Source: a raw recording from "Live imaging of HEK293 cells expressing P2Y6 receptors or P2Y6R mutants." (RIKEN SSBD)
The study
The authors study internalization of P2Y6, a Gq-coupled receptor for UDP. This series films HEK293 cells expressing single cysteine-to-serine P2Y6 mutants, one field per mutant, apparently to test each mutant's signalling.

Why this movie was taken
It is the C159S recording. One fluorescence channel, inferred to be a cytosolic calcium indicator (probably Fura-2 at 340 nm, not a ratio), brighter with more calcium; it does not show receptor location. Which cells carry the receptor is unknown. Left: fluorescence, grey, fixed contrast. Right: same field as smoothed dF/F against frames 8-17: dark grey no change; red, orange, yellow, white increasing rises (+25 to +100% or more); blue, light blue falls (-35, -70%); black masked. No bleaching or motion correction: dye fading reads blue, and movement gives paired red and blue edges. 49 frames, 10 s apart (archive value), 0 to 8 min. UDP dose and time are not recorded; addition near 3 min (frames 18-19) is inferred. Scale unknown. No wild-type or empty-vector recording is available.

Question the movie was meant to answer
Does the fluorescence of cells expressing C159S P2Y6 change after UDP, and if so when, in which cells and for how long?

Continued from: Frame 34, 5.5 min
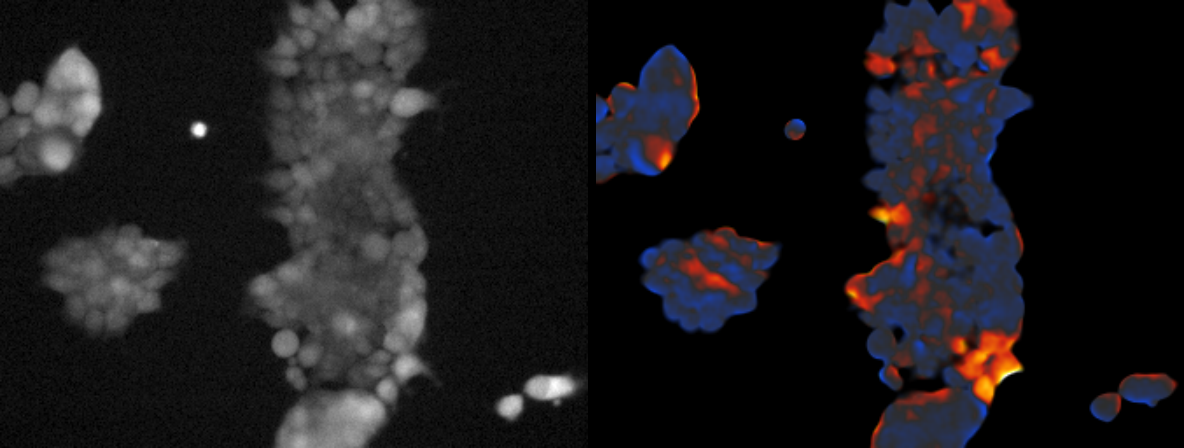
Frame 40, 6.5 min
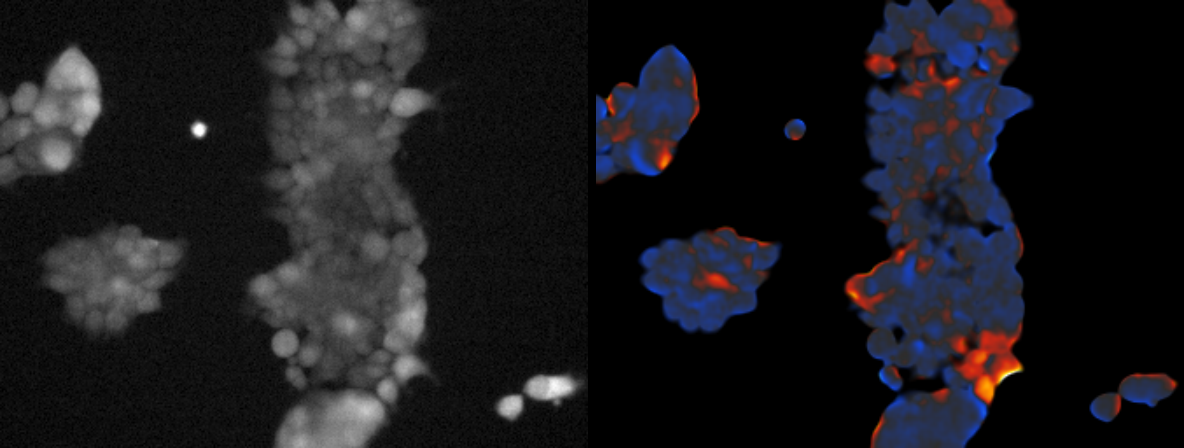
The last oscillating cells slow and fall quiet, so the UDP response now survives mainly as weak, steady rises. At the free edge midway along the sheet, the protruding cell does not fire again after 5.5 min, and the cell beside it rises at 5.7 and 6.0 min, then fades to near rest by 6.5 min. One cell of the interior pair and a margin cell near the upper end still fire at 5.7 and 6.2 min, about 30 s apart, then recover. Because these two lie far apart yet share frames, shared timing is poor evidence of coupling. Falling IP3, from UDP breakdown or receptor desensitization, or poorly refilled stores could each end the cycling.

The lower-end group stays raised with only a slight decline, consistent with continued entry or release. Its bright outer rim, like the unchanging one on the side bulge, may partly reflect cell movement, so I probably overstated its calcium. The lower island's interior row shrinks to one patch. Quiet cells drift lower, as with dye fading, and the loose pair remains unresponsive.

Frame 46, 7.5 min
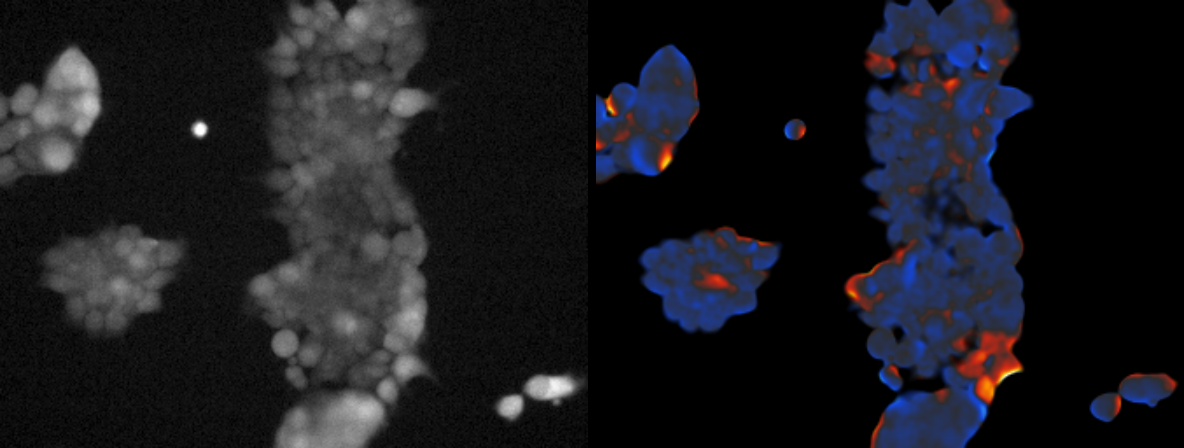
The oscillations have stopped: no cell fires a clear calcium pulse in this minute, so store release has probably fallen below the level needed for regenerative IP3-receptor opening. The midway interior cell and the upper margin cell, which had been firing about 30 s apart, stay quiet for more than a minute after 6.2 min, and the last faint rises beside the side bulge fade by about 6.8 min. UDP breakdown, receptor desensitization or poorly refilled stores could each explain this.

The lower-end group remains raised and weakens only slightly, without pulses. Slow calcium entry could hold it there, but so could cells that have shifted or thickened, so I was too quick to count all steady rises as surviving UDP response. The same caution applies to the lower island's interior patch, which persists nearly unchanged. The upper island's bright spot still borders a fall, favouring movement. Other cells sit slightly below baseline, consistent with dye fading, and the loose pair shows only movement-like edges.

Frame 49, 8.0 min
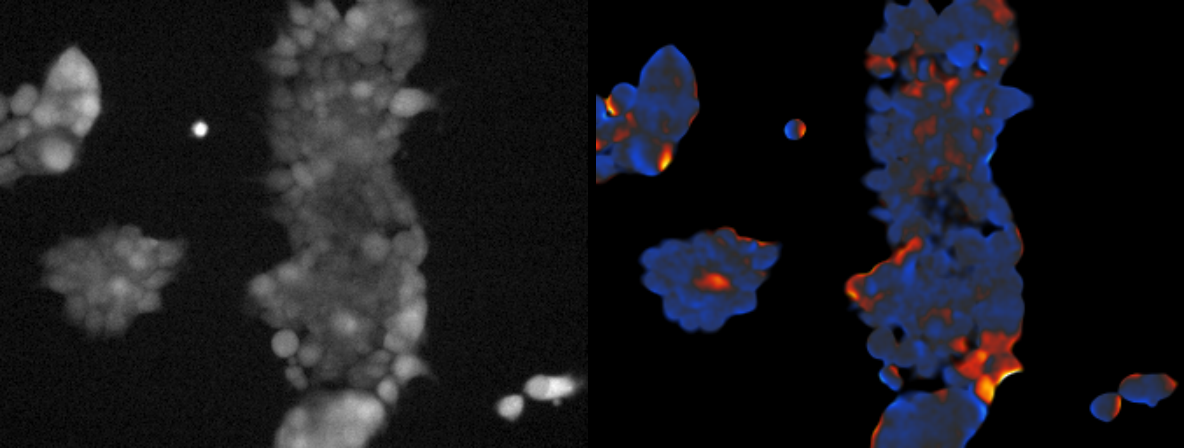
The cells stay free of strong calcium pulses to the end, nearly two minutes after the last clear ones, so the oscillating response seems to be over rather than paused. One spot in the lower-end group brightens by about 10% for a single frame at 7.8 min, no more than the weak flickers seen before UDP. Faint rises also gain slightly inside the sheet's upper half, in the lower island's interior patch and along the margin beside the side bulge. They build without the jump and fall of store release, so weak residual calcium entry, slow cell movement or a focus shift could explain them. The lower-end group holds its small rise, still unresolved between entry and changed cell shape.

Overall, many cells raised calcium together at 3.0 min. About two fifths of the responding area then pulsed roughly every 20 s, at first largely in step and later out of phase, with the last clear pulses at about 6.2 min. The rest mostly declined smoothly, and the strip along one side of the sheet largely stayed quiet. This fits C159S receptors still driving Gq, phospholipase C-β and IP3, so cysteine 159 is probably not essential for signalling. Without an empty-vector or wild-type recording, native receptors cannot be excluded, nor can normal strength be claimed.

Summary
In HEK293 cells, P2Y6 bound to UDP is known to activate Gq and phospholipase C-β. The resulting IP3 opens ER calcium channels, store-operated entry can prolong the rise, and pumps clear it. Before about 3 min the cells were mostly at rest, with weak scattered rises, clearest at 1.2-2.3 min, and two strong single-cell spikes at 2.5-2.7 min. At 3.0 min nearly half of the sheet and parts of the other groups raised calcium within one 10 s interval; about a tenth of the responding area more than doubled. Roughly two fifths of that area then oscillated, falling at 3.2 min and firing again at 3.3 and 3.7 min, about every 20 s and largely in step. Peaks shrank, some cells slipped out of phase, and intervals lengthened toward 30 s in the last active cells. The last clear pulses came at about 6.2 min, probably as IP3 fell, receptors desensitized or stores refilled poorly. The other responders mostly declined smoothly; even the brightest cell fell steadily, from about +140% at 3.0 min to +25% at 4.5 min. A strip along one side of the sheet stayed largely quiet. Faint rises at 8.0 min could be residual calcium entry or cell movement.

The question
The movie answers this partly. The dye signal clearly changes: many cells rise together at 3.0 min, when a drop in light from the medium suggests that fluid was added. Responders lie along much of the sheet, in the lower clump and in parts of both islands, while the side strip and loose pair stay near rest, and almost no new cells join later. About two fifths of the responding area gives pulses of 20 s or less that repeat until at latest 6.2 min; elsewhere the rise typically halves within 20-40 s and fades over one to three minutes. By 8.0 min only weak, ambiguous rises remain. This fits C159S still signalling through Gq, and four sister mutants also start to respond at the same frame. It cannot prove that, because UDP timing and receptor expression are unknown, and native receptors, such as the Gq-coupled P2Y1 of HEK293 cells (PMC12222587), or ATP released by fluid addition could contribute. Without wild-type cells, normal strength cannot be judged.

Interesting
First, responders and non-responders occupy neighbouring territories, best seen at 3.0 min. Uneven receptor expression, perhaps inherited within clones, could explain this. I am confident of the pattern, less so of the cause. Tagging the receptor and ending with carbachol or ionomycin would separate missing receptor from poor dye response or a failed calcium pathway.

Second, every clear flicker before 3.0 min, about ten spots including the two strong spikes, lay in cells that responded at 3.0 min, though responders cover only about 40% of the cell area. The resting activity may therefore depend on the same receptors. Leaked nucleotides could stimulate them, or the receptor could signal unprompted: in HeLa cells on a soft substrate, P2Y6 drove oscillations without added ligand that the antagonist MRS2578 did not stop, though not on glass (PMC11817550). Longer baselines with apyrase would test leaked nucleotides, and empty-vector cells would test whether the receptor is needed at all.

Third, separate groups oscillated in step for about a minute. A common start by UDP and similar cycle lengths could explain this without cell-to-cell signals, and the later loss of phase supports it. The alternation sits at the limit of 10 s sampling, so the true period may be shorter. Ratiometric imaging at one frame per second or faster, with measured receptor levels and calcium-free medium, would give the real period and show whether receptor number or calcium entry decides which cells oscillate.

